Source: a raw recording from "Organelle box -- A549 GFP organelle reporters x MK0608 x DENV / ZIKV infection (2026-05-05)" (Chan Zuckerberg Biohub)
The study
Live A549 human lung adenocarcinoma cells carry one GFP-tagged organelle marker and one mCherry virus reporter. Wells combine the antiviral MK-0608 (blocks viral genome replication) or its solvent DMSO with no infection, dengue or Zika virus. With this marker the listed conditions are uninfected with DMSO, uninfected with 30 µM MK-0608, and Zika with DMSO.

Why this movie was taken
It is one of 16 fields of well G2, uninfected with DMSO, the vehicle control. Fields may overlap and are not independent replicates. Top left: GFP-G3BP1, a stress granule marker. Top right: label-free phase, one plane. Bottom left: mCherry pAL17, a ZIKV translocation sensor; from general knowledge, such sensors are anchored in the endoplasmic reticulum and move into the nucleus once cut by the viral protease. Bottom right: merge, GFP green, mCherry magenta. Spinning-disk confocal, 0.353 µm per pixel; four frames, at 0, 6, 12 and 18 h after the first, so cells can move, divide or detach unseen. GFP is a maximum projection that may not span the cells' depth. Fluorescence is shown with gamma 0.7 and can saturate; bleaching, drift and focus are uncorrected.

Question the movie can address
Without virus or drug, how are G3BP1 and the sensor distributed in the cells, and does either change over 18 h?

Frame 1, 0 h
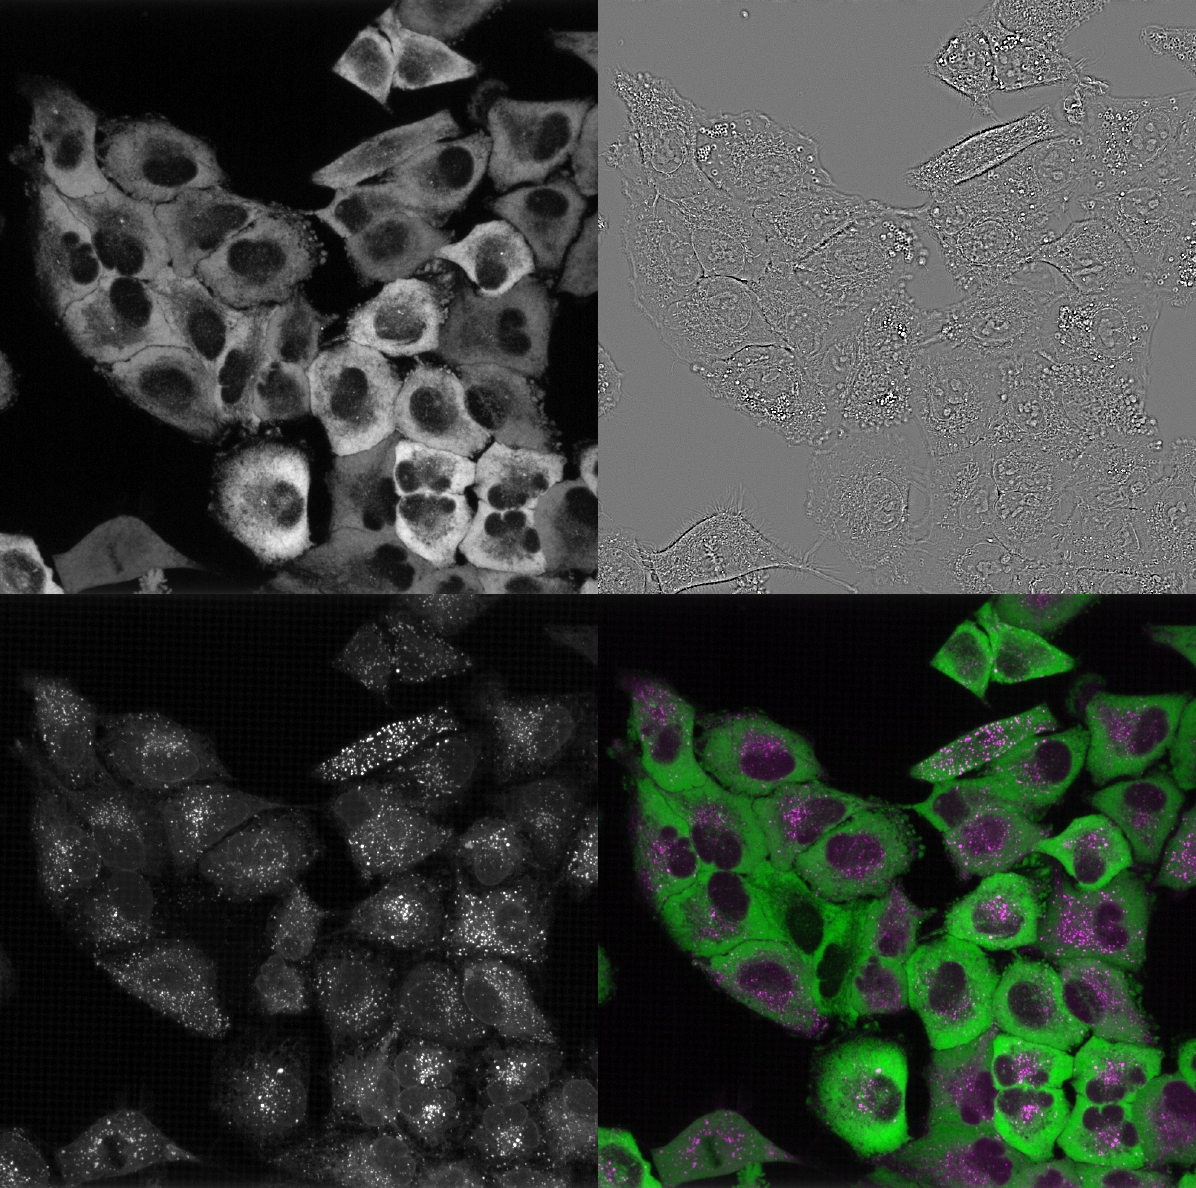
These A549 epithelial cells are uninfected and carry only DMSO, so they show how both reporters sit at rest. G3BP1 is an RNA-binding protein normally spread through the cytosol. When stress stalls translation and releases mRNA from ribosomes, it condenses with that RNA into stress granules. The pAL17 sensor should stay tethered to the ER until a viral protease frees its mCherry to enter the nucleus. With no protease here, the movie tests how stable both baselines are over 18 h.

The cells are spread in cohesive islands, and G3BP1 fills their cytoplasm but leaves the nuclei dark, some of them lobed. A few cells hold one or several tiny specks, too sparse to suggest a stress granule response. G3BP1 level varies severalfold between neighbours, probably reflecting expression. The sensor forms a dim haze, with a faint nuclear rim in some cells, plus bright, mainly perinuclear puncta. These may be lysosomes, where mCherry stays fluorescent (PMC3931630), or aggregates. No nucleus stands out as sensor-filled, and a few cells in the left island have almost no sensor. One large cell in the middle already blebs along its free edge.

One flattened cell near the lower edge is probably in metaphase, so the population appears to be cycling. G3BP1 is missing only from a narrow central bar, the chromosome plate, whereas the sensor is missing from a wider zone around it. That fits a soluble protein that enters the spindle and a membrane-bound one that cannot: in other human cells the mitotic spindle lies in a zone largely free of ER (PMC9066052).

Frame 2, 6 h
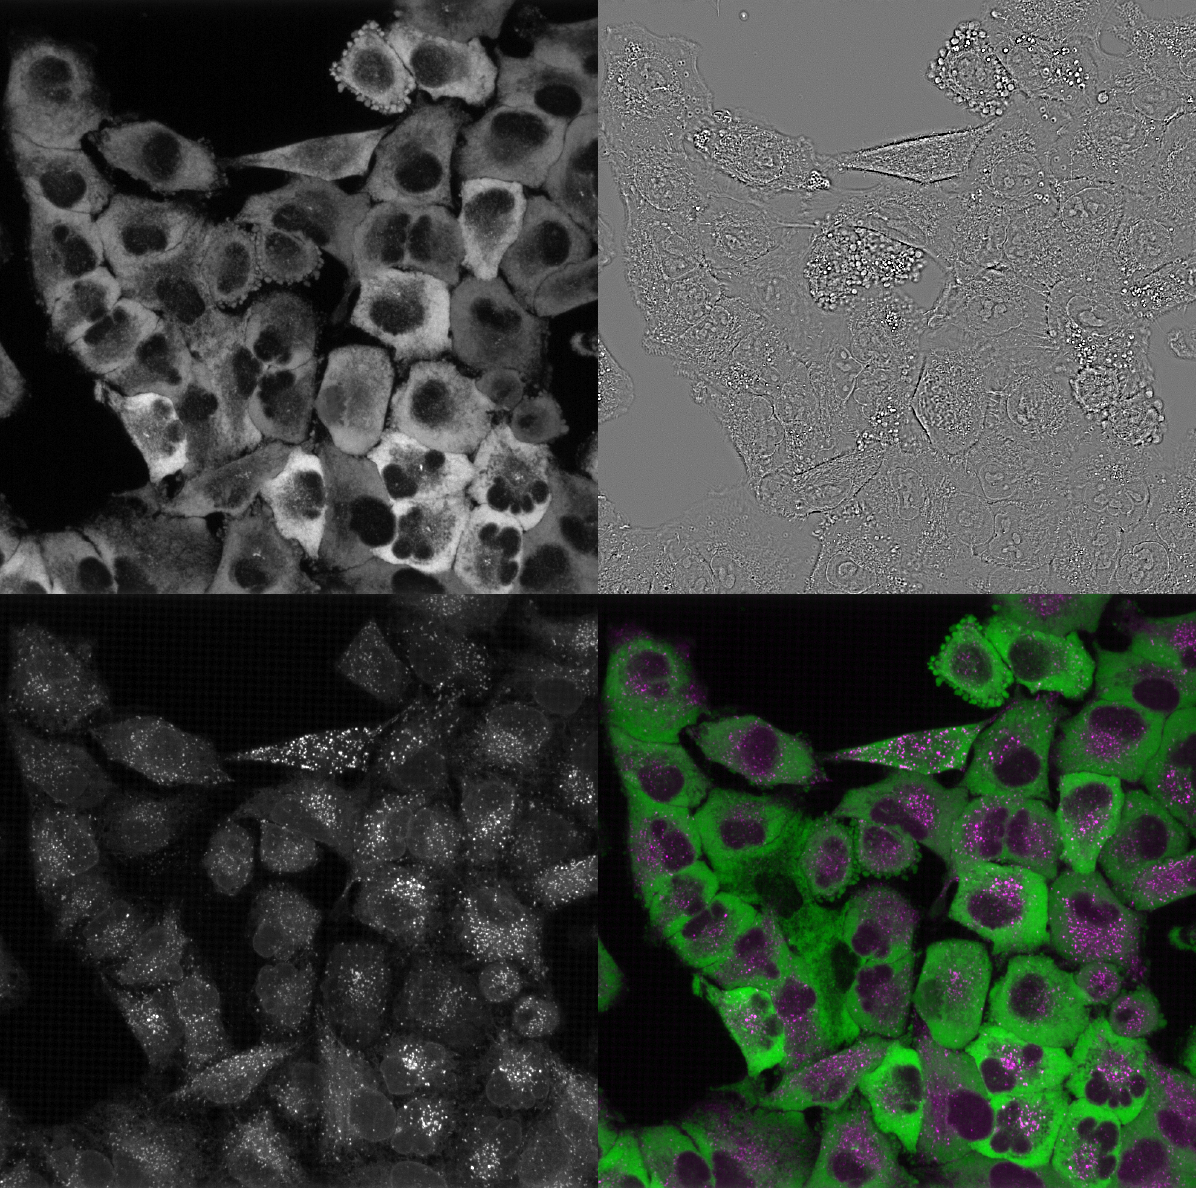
The uninfected cells keep both reporters in their resting arrangement while they migrate and probably divide. Cell cover rises from about 64% to 75% of the field as the islands close much of the cleft between them and cells occupy part of the bare ground along their lower margin. The large, solitary G3BP1-bright cell that stood there has been replaced by two smaller cells of matching G3BP1 level, probably its daughters, although the division was unseen.

In the middle, where one large cell blebbed along its free edge at 0 h, two compact cells ringed with blebs now lie side by side, similar in size and sensor level and with intact nuclei. They are probably its daughters, but early death is not excluded. A G3BP1-bright cell at the upper edge, smooth at 0 h, is also ringed with blebs. Two small rounded cells at the right show only a compact G3BP1-poor core instead of a full nucleus, so they have probably just divided. The 0 h metaphase cell cannot be traced.

G3BP1 stays diffuse and excluded from nuclei. A few cells show bright specks or a short rod beside the nucleus, but without granules scattered through the cytoplasm this is not a convincing stress response. The lower-right group of multilobed cells persists, so lobing there is tolerated rather than a sign of imminent death.

The sensor remains punctate and perinuclear without filling nuclei, as expected without protease, and sensor-poor cells persist in the left island. Its puncta are somewhat dimmer while its haze is not.

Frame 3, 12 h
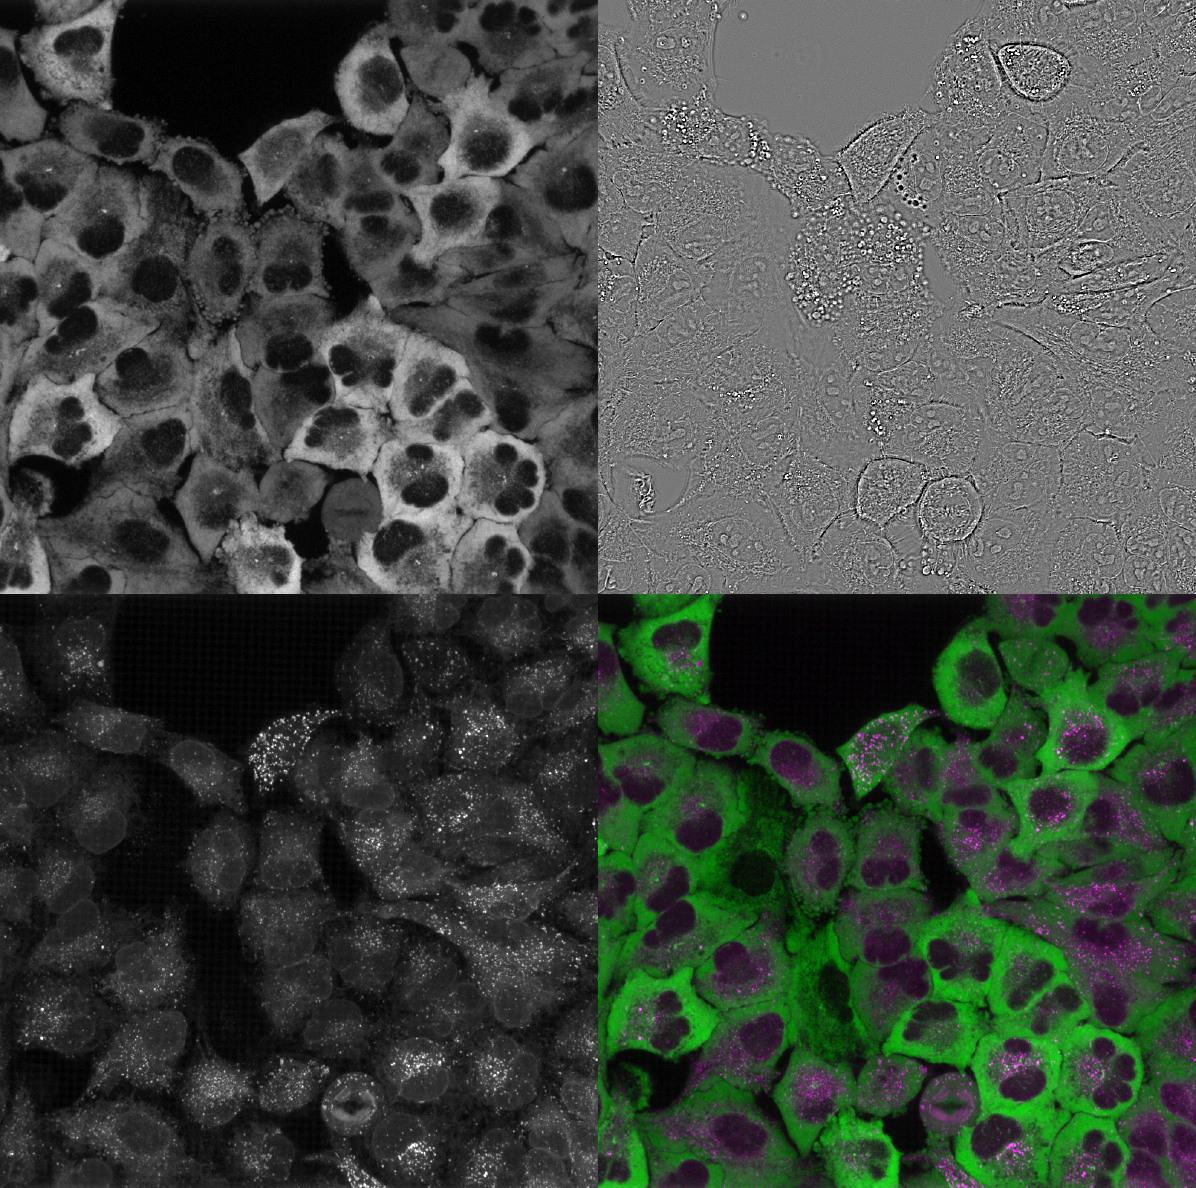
The uninfected culture keeps growing: cells now cover about 86% of the field, including most of the bare ground along the left island's lower margin, and at least one is dividing. A rounded cell near the lower edge excludes G3BP1 from a narrow central bar, consistent with metaphase chromosomes. Its sensor is not spread evenly: the haze gathers in curved sheets around a clear spindle zone, with puncta nearer the cell edge. The sensor therefore still behaves as a membrane protein after nuclear envelope breakdown, as expected of intact, ER-bound reporter. A second rounded cell, near the upper right, has a faint G3BP1-poor band and is probably also in mitosis.

The two blebbed cells in the middle are still attached, broader and with intact nuclei, so imminent death was not their fate. Blebs present again 6 h later are too lasting for simple re-spreading after division; a blebbing habit shared with their probable mother at 0 h fits better. The bleb-ringed cell at the upper edge now looks smooth. Just above the middle pair, the elongated, puncta-rich cell has shortened and broadened, probably as it migrates. In a remaining gap at the lower left, a shrunken, refractile cell may be dying.

Elsewhere G3BP1 remains diffuse with isolated juxtanuclear specks, sensor puncta remain cytoplasmic and sensor-poor cells persist. Neither protein has changed location, but summed puncta signal per cell area is about 40% below the start while the haze has not fallen. Bleaching or turnover of long-lived puncta could explain this.

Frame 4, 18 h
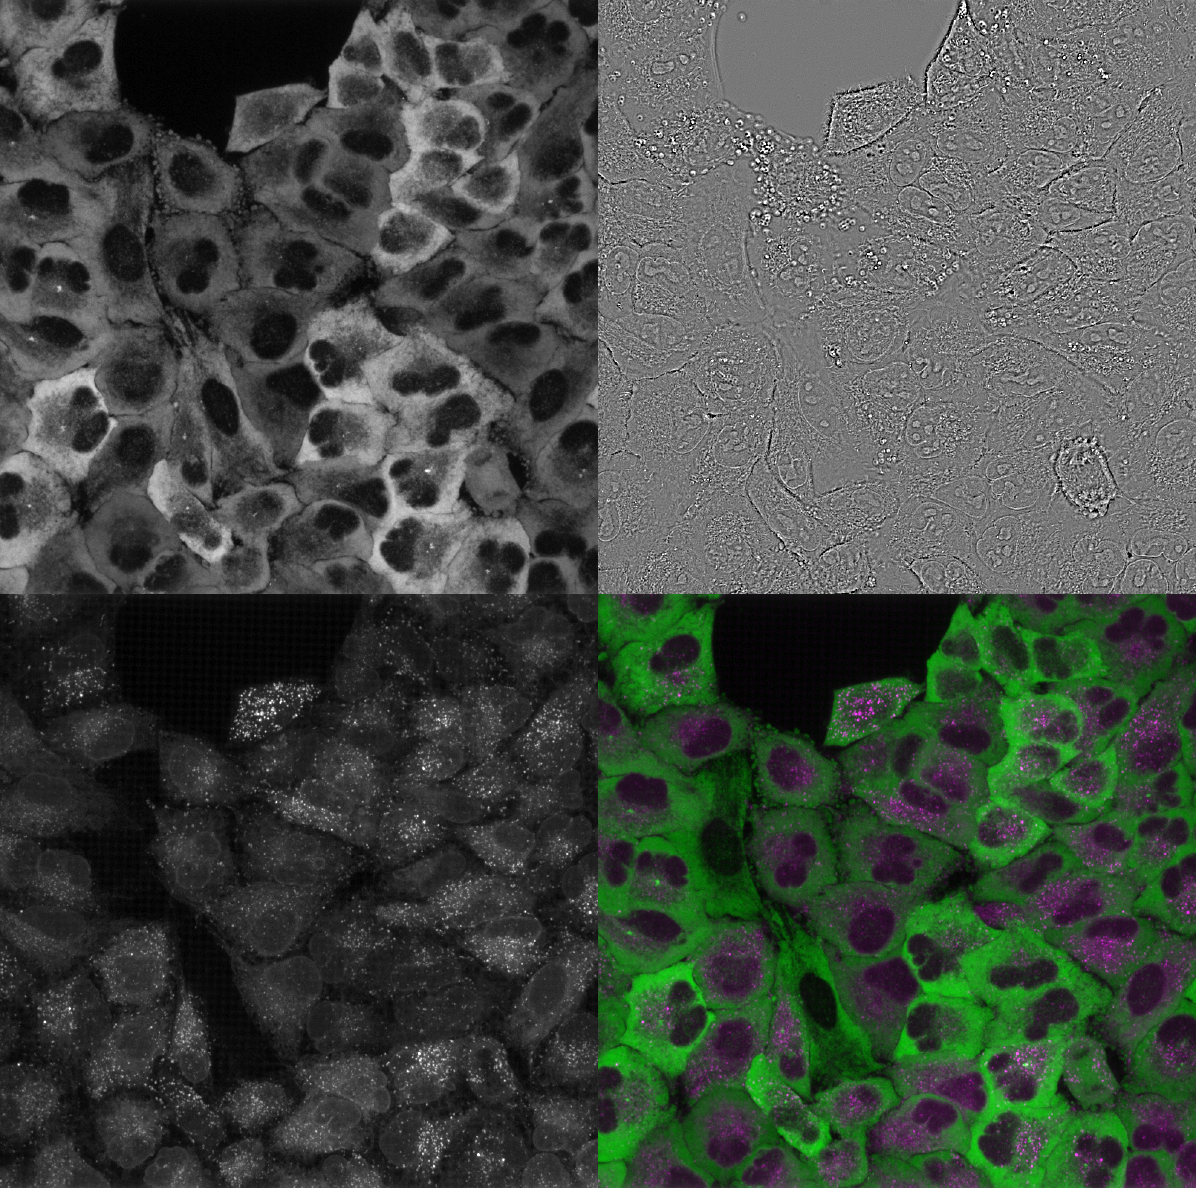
The uninfected population keeps growing toward confluence, at about 90% cover, and both reporters end where they began in location. Near the upper right, where two large G3BP1-bright cells sat at 12 h, four smaller ones now lie together. Just above them, four more small G3BP1-bright cells occupy the place of one bright cell and the rounded, probably mitotic one. Most are probably daughters that inherited high expression, although the divisions were unseen. A rounded, blebbed cell near the lower right excludes G3BP1 from two bands about 14 µm apart near its opposite ends, probably chromosomes separating in anaphase. The 12 h metaphase cell is no longer rounded, so it probably divided, but its daughters cannot be identified.

Spreading cells have closed the lower-left gap, where the shrunken cell is gone, probably detached. The middle blebbed pair has broadened and largely lost its blebs, so that blebbing was reversible; their neighbour bordering the upper bare patch remains blebbed.

G3BP1 stays cytosolic with isolated specks, and sensor puncta remain outside nuclei. Two sensor-poor cells persist, stretched between neighbours. The puncta keep dimming, to about half their starting signal per cell area, while the haze is slightly stronger. Total sensor loss would not do this; bleaching of long-lived puncta while new sensor replenishes the ER, or slower delivery to the puncta, could. Without virus, neither growth nor crowding visibly triggers stress granules or sensor translocation at these sampled times.

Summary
Uninfected A549 cells keep G3BP1 dispersed through the cytosol, available to condense with mRNA under stress. The pAL17 sensor should stay ER-anchored without viral protease. At 0 h, cohesive islands show diffuse, nucleus-excluded G3BP1 at very unequal levels. The sensor forms a dim haze, faint nuclear rims and mainly perinuclear puncta, which may be lysosomal or aggregated. Cell cover then rises from about 64% of the field to 75, 86 and 90%. By 6 h, cells have closed much of the cleft between islands, a lone G3BP1-bright cell has given way to two, and several cells are compact or blebbed. At 12 h, one rounded cell has a clear metaphase-like plate, another probably does, and one shrunken cell may be dying. By 18 h, the middle blebbed pair has spread, eight small G3BP1-bright cells crowd the upper right, and another rounded cell is probably in anaphase. Growth, migration and probable division proceed without moving either reporter, but the sensor puncta dim steadily.

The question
The movie answers partly. All four frames show G3BP1 diffuse in the cytosol and largely absent from nuclei, with only isolated specks and no convincing stress granule response. The sensor remains a dim haze with cytoplasmic puncta, and no interphase nucleus becomes clearly sensor-filled. A Zika-infected field of the same experiment shows what a response looks like: by 18 h many cells hold scattered G3BP1 granules and many nuclei fill with sensor. The sensor's nuclear baseline is not zero: many nuclei carry faint signal, perhaps including ER above or below them. In the 12 h mitotic cell the sensor stays on membranes around a clear spindle zone, matching the ER-free spindle region of other human cells (PMC9066052), so mitosis did not mimic cleavage there.

One thing does change. Summed puncta signal per cell area falls by about half over 18 h while the haze rises slightly. Two other uninfected fields, one with MK-0608, show a similar fall, and puncta barely widen, so neither DMSO nor gross defocus explains it. Bleaching, which is uncorrected, and turnover cannot be separated. Granules lasting less than 6 h could be missed, and one field cannot represent the well.

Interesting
First, multilobed nuclei recur in all frames, notably among the G3BP1-bright cells at the lower right. They could reflect faulty chromosome segregation or a soft lamina, and lobing may run in lineages. I am confident of the shape, but not of its cause or any link to G3BP1 level. Frequent imaging with a DNA label, lamin staining and parental cells would test this.

Second, one middle cell blebs at 0 h, two bleb-ringed cells take its place at 6 and 12 h, and they largely smooth by 18 h. Reversible loosening of the membrane from the cortex, perhaps passed through a division, is plausible. I am fairly sure of recovery, provided these are the same cells, and less sure of their parentage. Minute-scale imaging with actin and caspase reporters, with and without a myosin inhibitor, would separate this from apoptosis.

Third, a few flat cells lack most sensor signal but retain G3BP1, probably through sensor silencing or loss. I am confident of the low signal and moderately sure of the cause. Sorting them and measuring sensor DNA and mRNA would test it; infected, they could be false negatives.

